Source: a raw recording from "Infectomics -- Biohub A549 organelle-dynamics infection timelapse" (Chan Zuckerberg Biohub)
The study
Live A549 human lung adenocarcinoma cells are imaged over time on a combined label-free and light-sheet microscope to follow organelles during viral infection. With this marker, the archive holds 45 dengue virus fields (MOI 5, five wells) and 9 uninfected control fields (one well).

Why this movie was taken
It is one of the dengue virus, MOI 5, fields, and was not chosen for what it shows. Left panel: fluorescence, green = SEC61B (endoplasmic reticulum), magenta = pAL40 (viral infection reporter). The record does not explain pAL40; in general, flavivirus sensors of this kind are anchored in the endoplasmic reticulum and move into the nucleus once cut by the viral protease. Right panel: label-free phase of the same field, one plane. 67 frames, 30 min apart, from 3 h to 36 h after infection, taking the archive's 'hours post perturbation' as the first frame; 0.227 µm per pixel. Frame 52 appears to be the one empty in the archive, shown black. The fluorescence is a projection that may not span the cells' whole depth, with gamma 0.7 and fixed contrast; the brightest parts can saturate. Bleaching, drift and focus are uncorrected.

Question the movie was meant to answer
Do the endoplasmic reticulum marker, the infection reporter and cell shape change over time after dengue virus is added, and if so when and in which cells?

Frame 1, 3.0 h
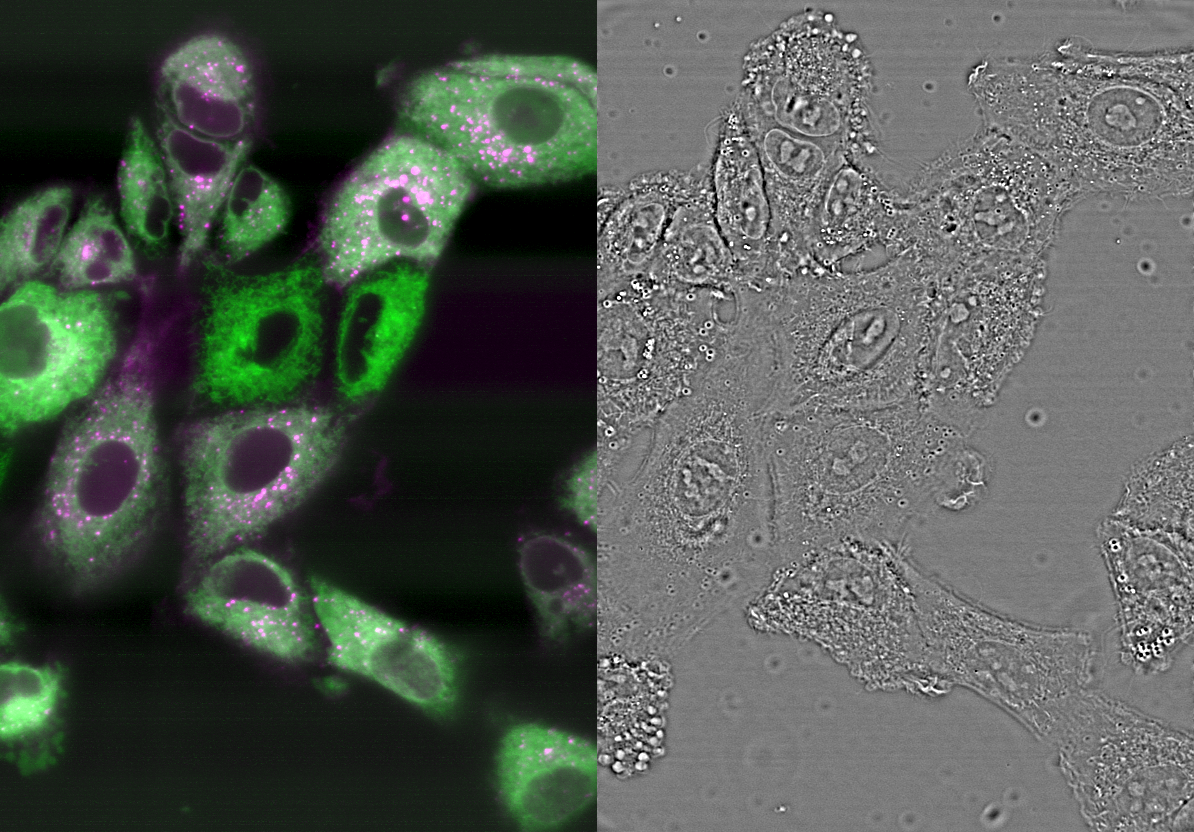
These A549 cells are lung epithelial cells whose endoplasmic reticulum (ER) is both a protein-export factory and the place dengue must take over. SEC61B, part of the ER translocon, marks that membrane: it fills the cytoplasm as a fine mesh and rims many nuclei, continuous with the nuclear envelope. In other work, dengue RNA is translated at the ER into a polyprotein, which is cut partly by the viral NS2B-NS3 protease, and the virus folds ER membrane into replication compartments. If pAL40 works like related sensors, protease activity would release it from the ER into the nucleus, so the test is whether nuclei gain signal, in which cells, and whether ER remodelling or rounding follows.

At 3 h the system looks like a pre-replication baseline. Most reporter lies in the cytoplasm, as haze overlapping the ER plus bright perinuclear puncta, probably reporter aggregates or lysosomes rather than viral structures. Most nuclei are darker than their cytoplasm, though several hold faint reporter haze and one has a few bright spots over it, so low nuclear signal alone cannot mean infection. Reporter level varies, and two central neighbours show almost none, so they may be blind to the assay. Phase shows mostly spread cells with intact nuclei and distinct nucleoli; a few are already thick and granular.

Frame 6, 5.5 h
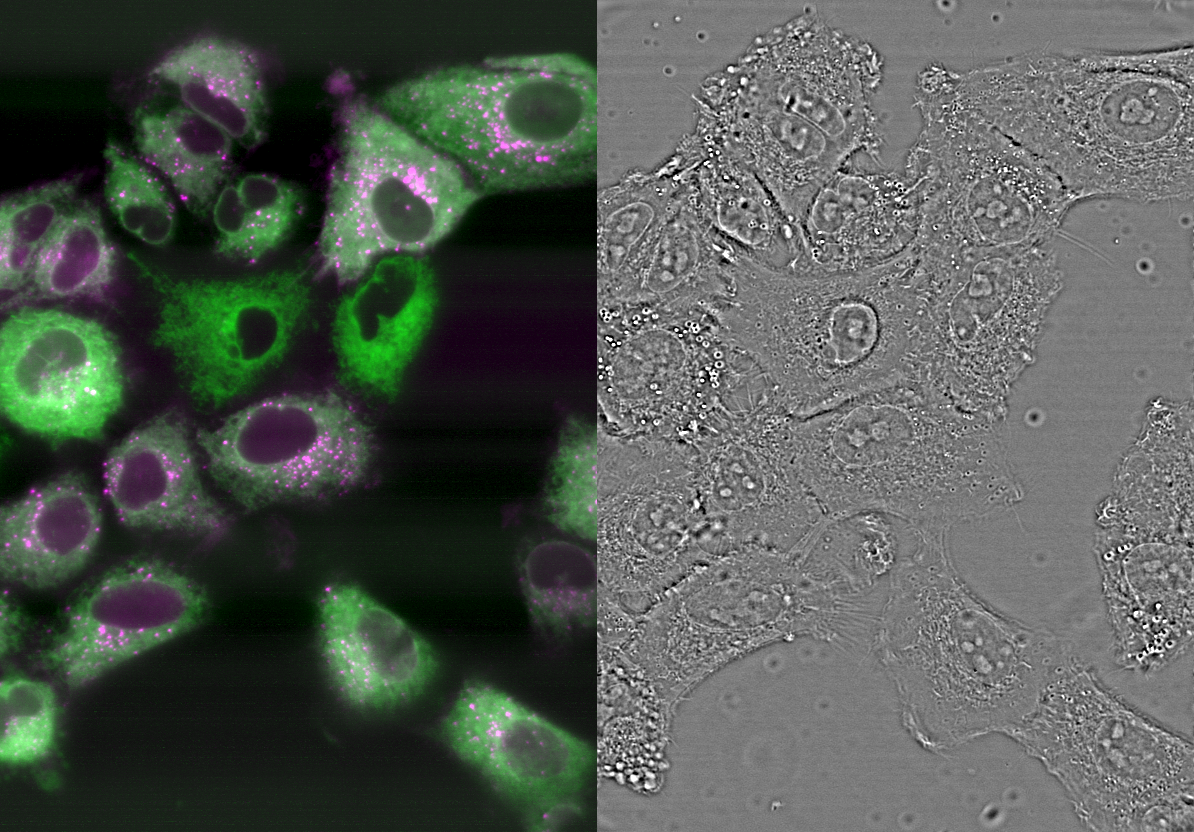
One A549 cell left of centre completes mitosis, so the cells are still cycling 5.5 h after virus addition. Its nucleus is intact at 3.5 h. By 4.0 h the nuclear border is gone and the ER and reporter signals spread across the cell, as expected when the envelope breaks down. By 4.5 h there are two rounded daughters tethered by thin retraction fibres, and by 5.5 h both have flattened and rebuilt nuclei that exclude SEC61B. Reporter puncta are passed to both. This brief, reversible rounding is division, not virus-induced damage, and mitosis also mixes nuclear and cytoplasmic contents, so reporter near chromatin at 4.0 h would not indicate protease activity.

No nucleus shows a clear switch to reporter accumulation. A few, including one below the daughters, look slightly fuller, but the change is small and needs to persist. The two central cells remain almost reporter-free, while neighbours crawl and reshape with their ER mesh still continuous. This fits protease levels still too low to detect, or uninfected cells.

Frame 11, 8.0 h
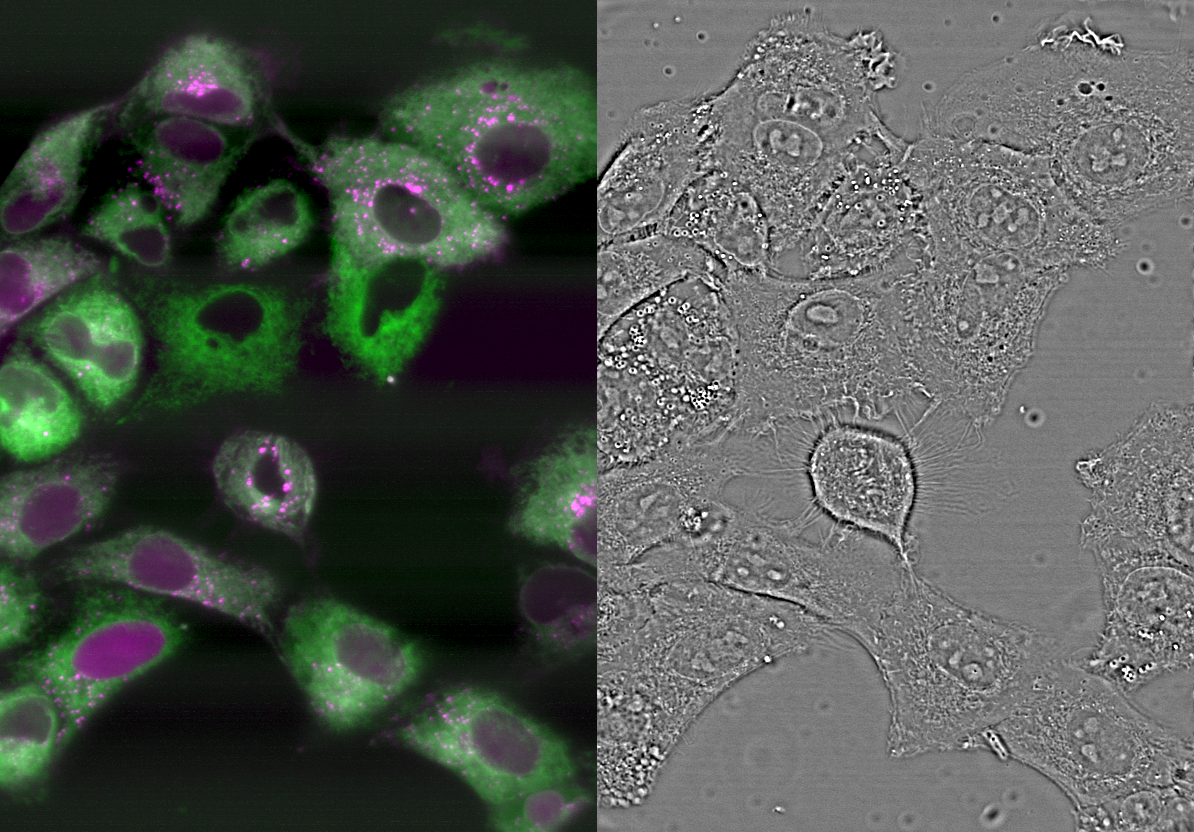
One A549 cell now gives the first convincing sign of dengue protease activity. In the spread cell at lower left, flagged earlier as slightly fuller, nuclear pAL40 about equals the cytoplasmic level at 5.5 h, passes it at 6.0 h, is about twice it at 7.0 h and about four times it at 8.0 h. Part of that rise comes from the cytoplasm, whose haze falls by roughly 40% over the same time, as expected if NS2B-NS3 frees reporter from the ER for nuclear import. The nuclear envelope stays intact throughout, so mitotic mixing cannot explain it. Its ER mesh and flat shape look unchanged, so the reporter switch precedes visible damage. Another ER-anchored dengue reporter began entering nuclei at about 8 h [PMC9640912], so this cell is on the early side. Other nuclei show at most modest gains, up to about 1.4 times their cytoplasm, probably reflecting uneven viral entry or replication.

Division continues alongside. The SEC61B-rich, vesicle-laden cell at the left edge rounds at 6.0 h, is two daughters by 6.5 h and has rebuilt lobed nuclei by 7.0 h. At 8.0 h the cell below the reporter-poor pair rounds on retraction fibres; its nuclear reporter has dispersed and puncta ring a dark centre, probably condensed chromosomes, so this is mitosis rather than cytopathic rounding.

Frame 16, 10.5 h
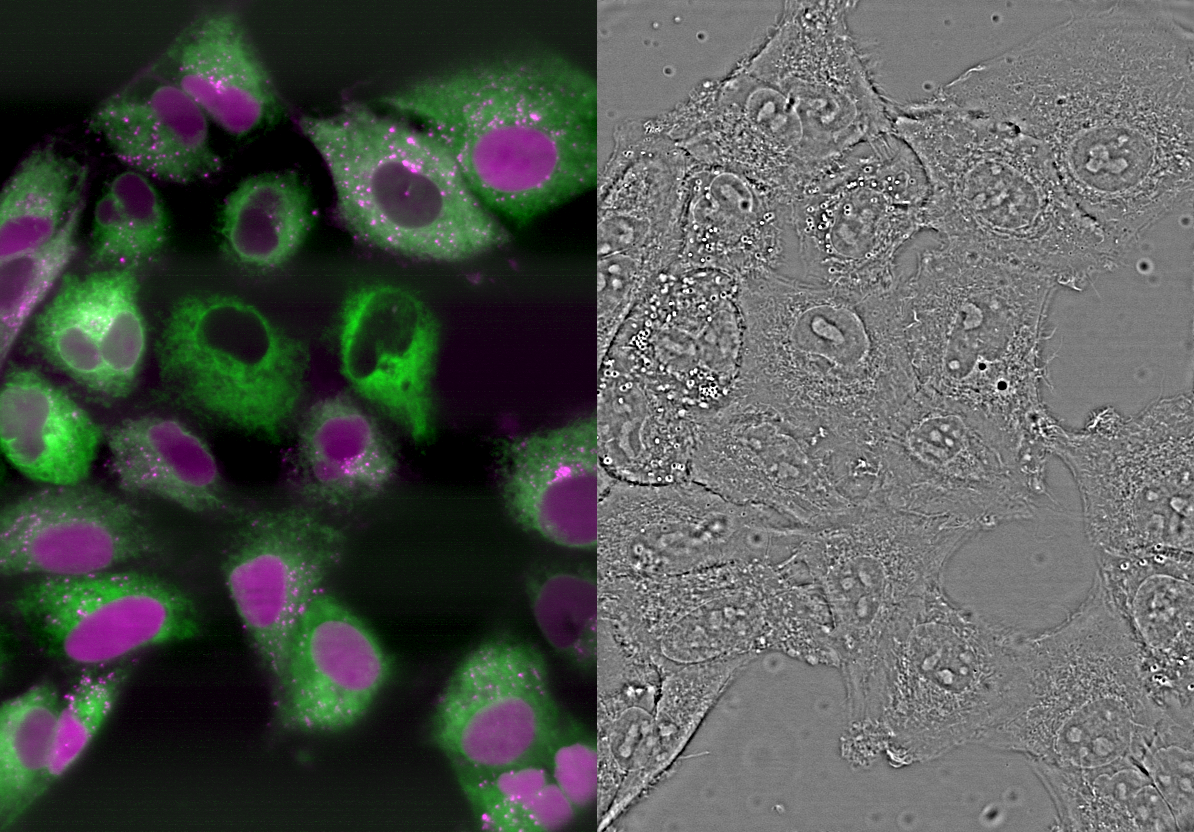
Dengue protease activity now appears to spread through much of the field, as reporter moves from cytoplasm to nucleus in cell after cell. The large upper-right cell switches most clearly: its nucleus is darker than its cytoplasm at 8.0 h, gains pAL40 steadily from about 9.0 h and is strongly filled by 10.5 h, while its cytoplasmic haze fades to leave mostly SEC61B. This fits cleavage and import of existing reporter. Several lower cells and the upper pair follow, so some of the earlier modest gains were probably early switches.

The adjoining cell keeps a dark nucleus and reporter-rich cytoplasm, which argues against a field-wide imaging change; it may be uninfected or at an earlier stage. The reporter-poor pair remains uninformative.

The mitotic cell divides by 8.5 h, and its daughters' nuclei continue filling after their envelopes re-form, suggesting that protease activity is present in both. Switched cells stay spread with their ER largely continuous, so there is still no clear cytopathic change.

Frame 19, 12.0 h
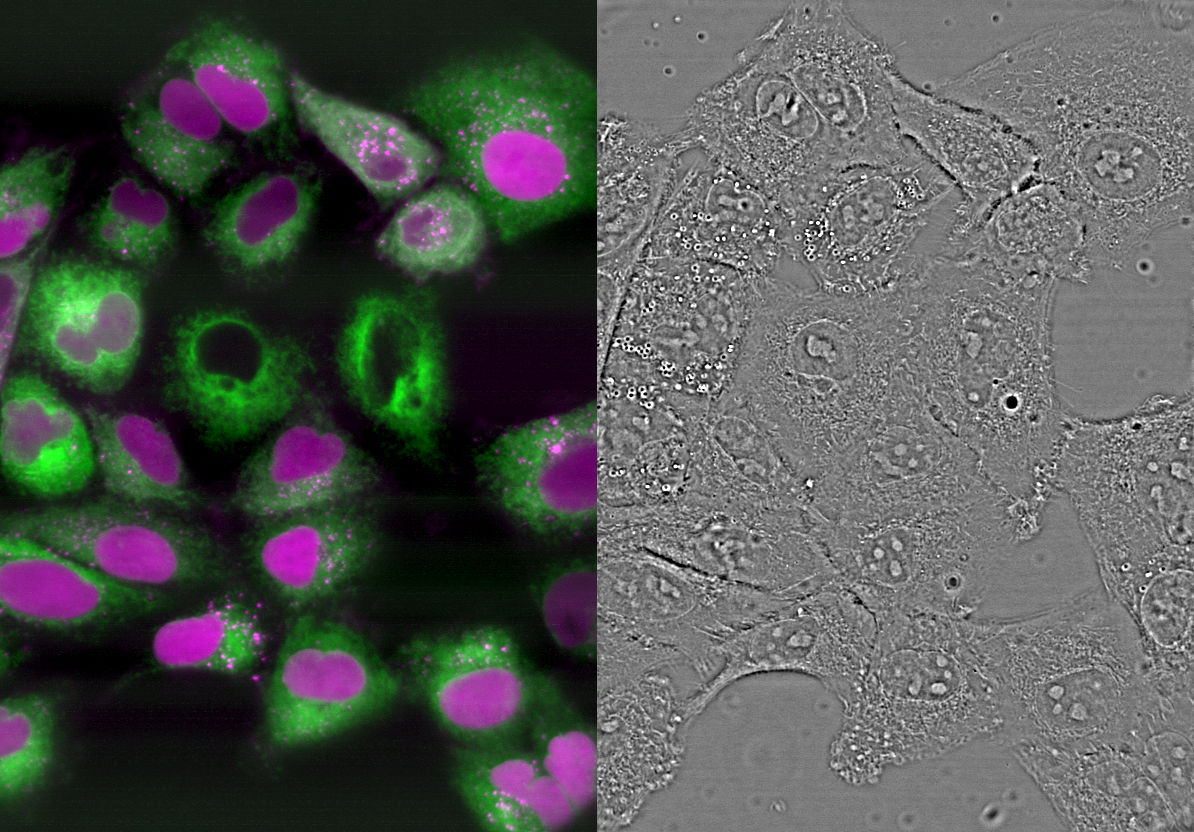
Dengue protease activity probably keeps building in cells that have already switched, while cells with and without a clear switch go on dividing or moving. Nuclear pAL40 rises further in the large upper-right cell, the upper pair and the two daughters below the reporter-poor pair. The small vesicle-laden cells at upper left, only weakly filled at 10.5 h, now follow.

The dark-nucleus cell used as a comparison enters mitosis: by 11.5 h it has contracted around a dark, irregular centre, probably condensed chromosomes, and by 12.0 h it is two daughters. They keep reporter-rich cytoplasm; the faint nuclear haze and overlying puncta could be mitotic carry-over, so only continued filling would suggest cleavage.

A strongly switched cell at lower left crawls beneath its neighbour, so reporter release has not stopped motility. Both reporter-poor cells show small rounded gaps in the SEC61B network beside the nucleus, perhaps vacuoles. One had them already at 10.5 h, so they cannot yet be assigned to infection.

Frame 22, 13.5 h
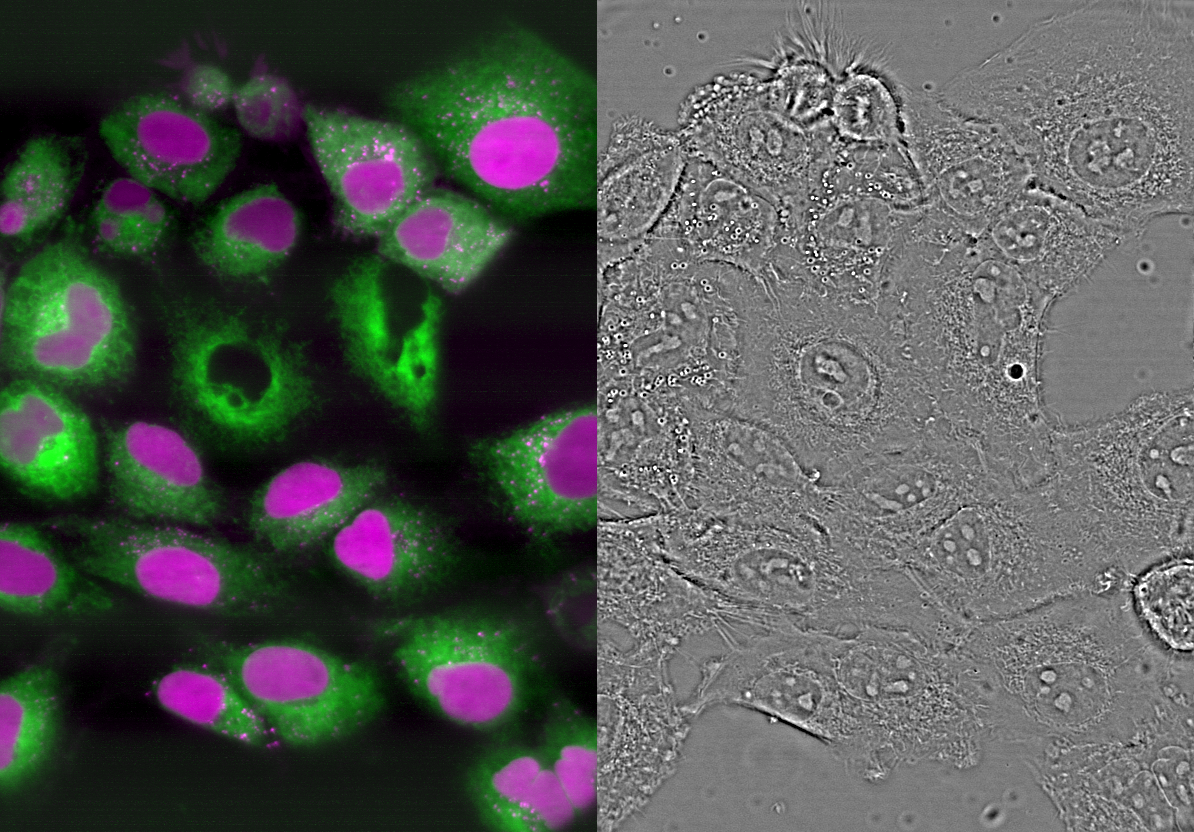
The former dark-nucleus cell now probably does have dengue protease activity, because its daughters keep importing pAL40 after mitosis. At 12.0 h their nuclei held only faint haze; by 13.0–13.5 h both are evenly filled above the cytoplasm. Carry-over alone would not keep rising after the envelope re-forms, so this cell was probably at an earlier infection stage rather than uninfected. Its daughters' cytoplasm is still reporter-rich, as expected if uncut reporter remains. The daughters below the reporter-poor pair also keep filling.

Reporter release has not blocked division: one of the strongly switched upper pair still has a filled nucleus at 13.0 h, yet at 13.5 h two rounded bodies sit there on retraction fibres, with dim, dispersed reporter. Division is likeliest, with the dimness perhaps due to rounding out of the imaged depth. A cell at the right edge also rounds and loses its nuclear signal; mitosis or early cytopathic rounding could explain it, and respreading would decide.

The reporter-poor pair's ER gaps persist, one pressed against the nucleus.

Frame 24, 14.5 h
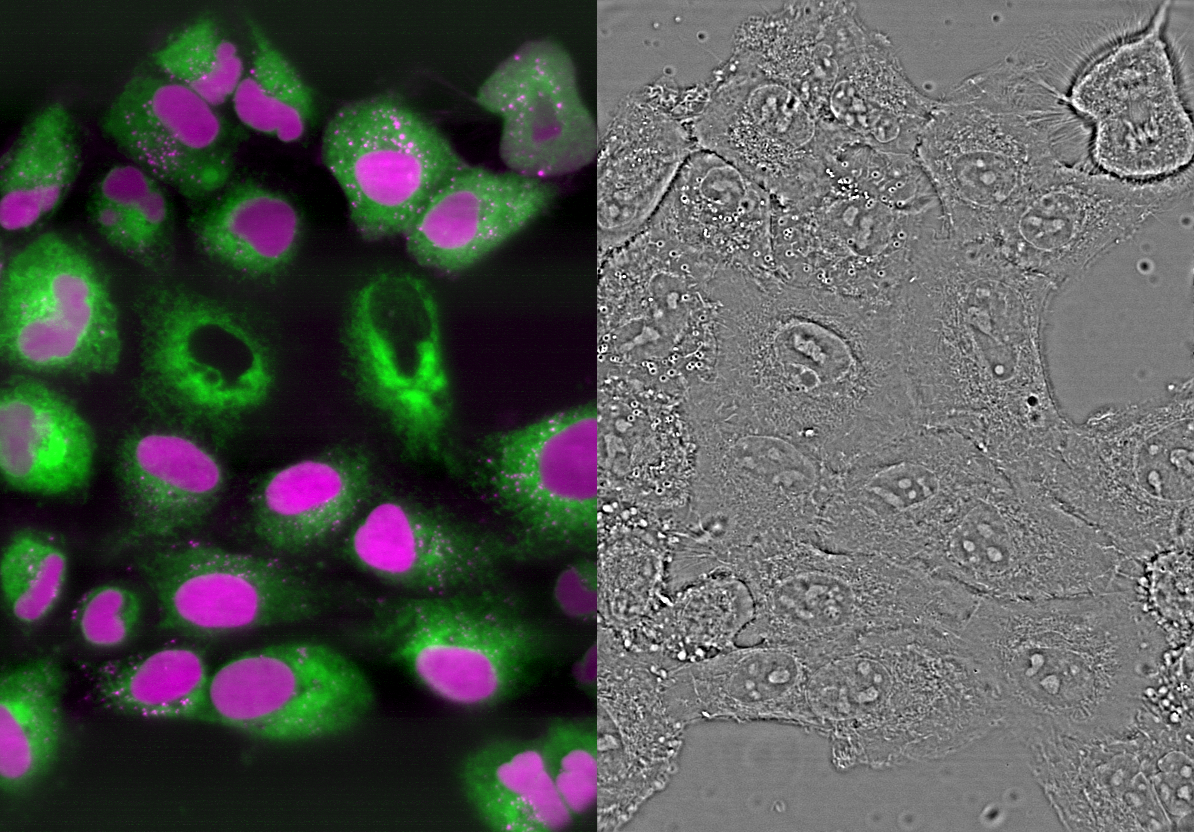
Dengue protease activity still does not stop the cell cycle: several reporter-positive A549 cells pass through mitosis. The large upper-right cell, strongly switched at 13.5 h, loses its nucleoli and most of its nuclear pAL40 by 14.0 h. By 14.5 h it has rounded and phase shows two separating chromosome sets, so it is in anaphase. This signal loss is reporter escaping as the nuclear envelope breaks down, not reversal of infection.

The switched cell at the left edge forms a metaphase plate at 14.0 h and two daughters with refilled nuclei by 14.5 h. The upper rounded bodies also become two filled daughters by 14.0 h, confirming division, and the right-edge cell does likewise, favouring mitosis over cytopathic rounding. Refilling within about 30 min probably reflects re-import of already-cut reporter; the former dark-nucleus cell's daughters filled more slowly, as expected if cleavage was limiting.

The reporter-poor pair's nuclei stay empty. Interphase cells keep their ER and spread shape, without clear cytopathic change.

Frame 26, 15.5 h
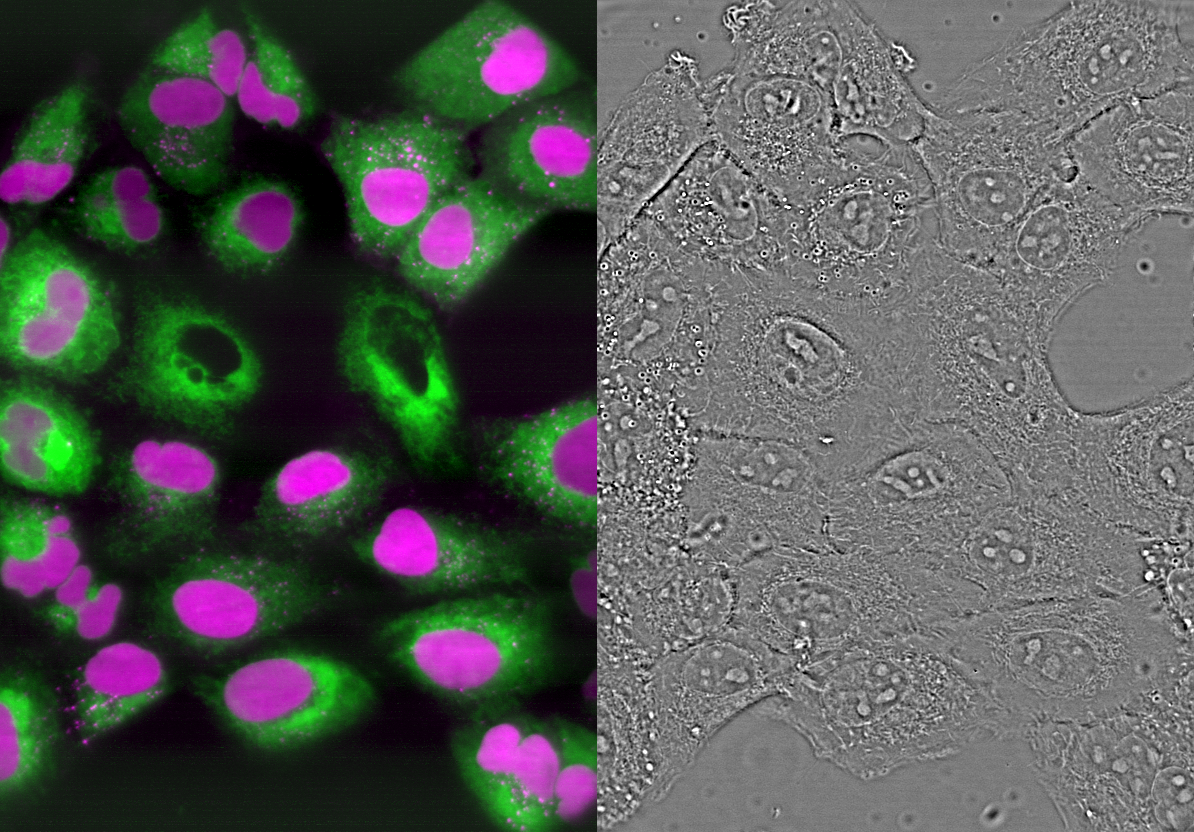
The large upper-right A549 cell completes mitosis and re-imports its cut reporter, confirming that its dim signal at 14.5 h was envelope breakdown. By 15.0 h it is two flattened daughters with pAL40 already concentrated in both nuclei, and by 15.5 h the nuclei are larger and brighter, with nucleoli re-formed. This refilling is about as fast as in the left-edge division, again fitting a pool cleaved before mitosis, although new cleavage could add to it.

Nuclear shape is now changing in some reporter-positive cells. The newly divided left-edge daughters go from curved to strongly lobed nuclei, while a nucleus below the reporter-poor pair, smooth at 14.5 h, gains a bulge at one end that persists. Uneven envelope reassembly could explain the daughters; cytoskeletal or ER pressure might explain the interphase nucleus. Vesicle-laden cells had lobed nuclei by 7.0 h, so lobing is not specific evidence of viral damage.

The left reporter-poor cell's ER gaps become more distinct against its nucleus, but its infection status remains unknown.

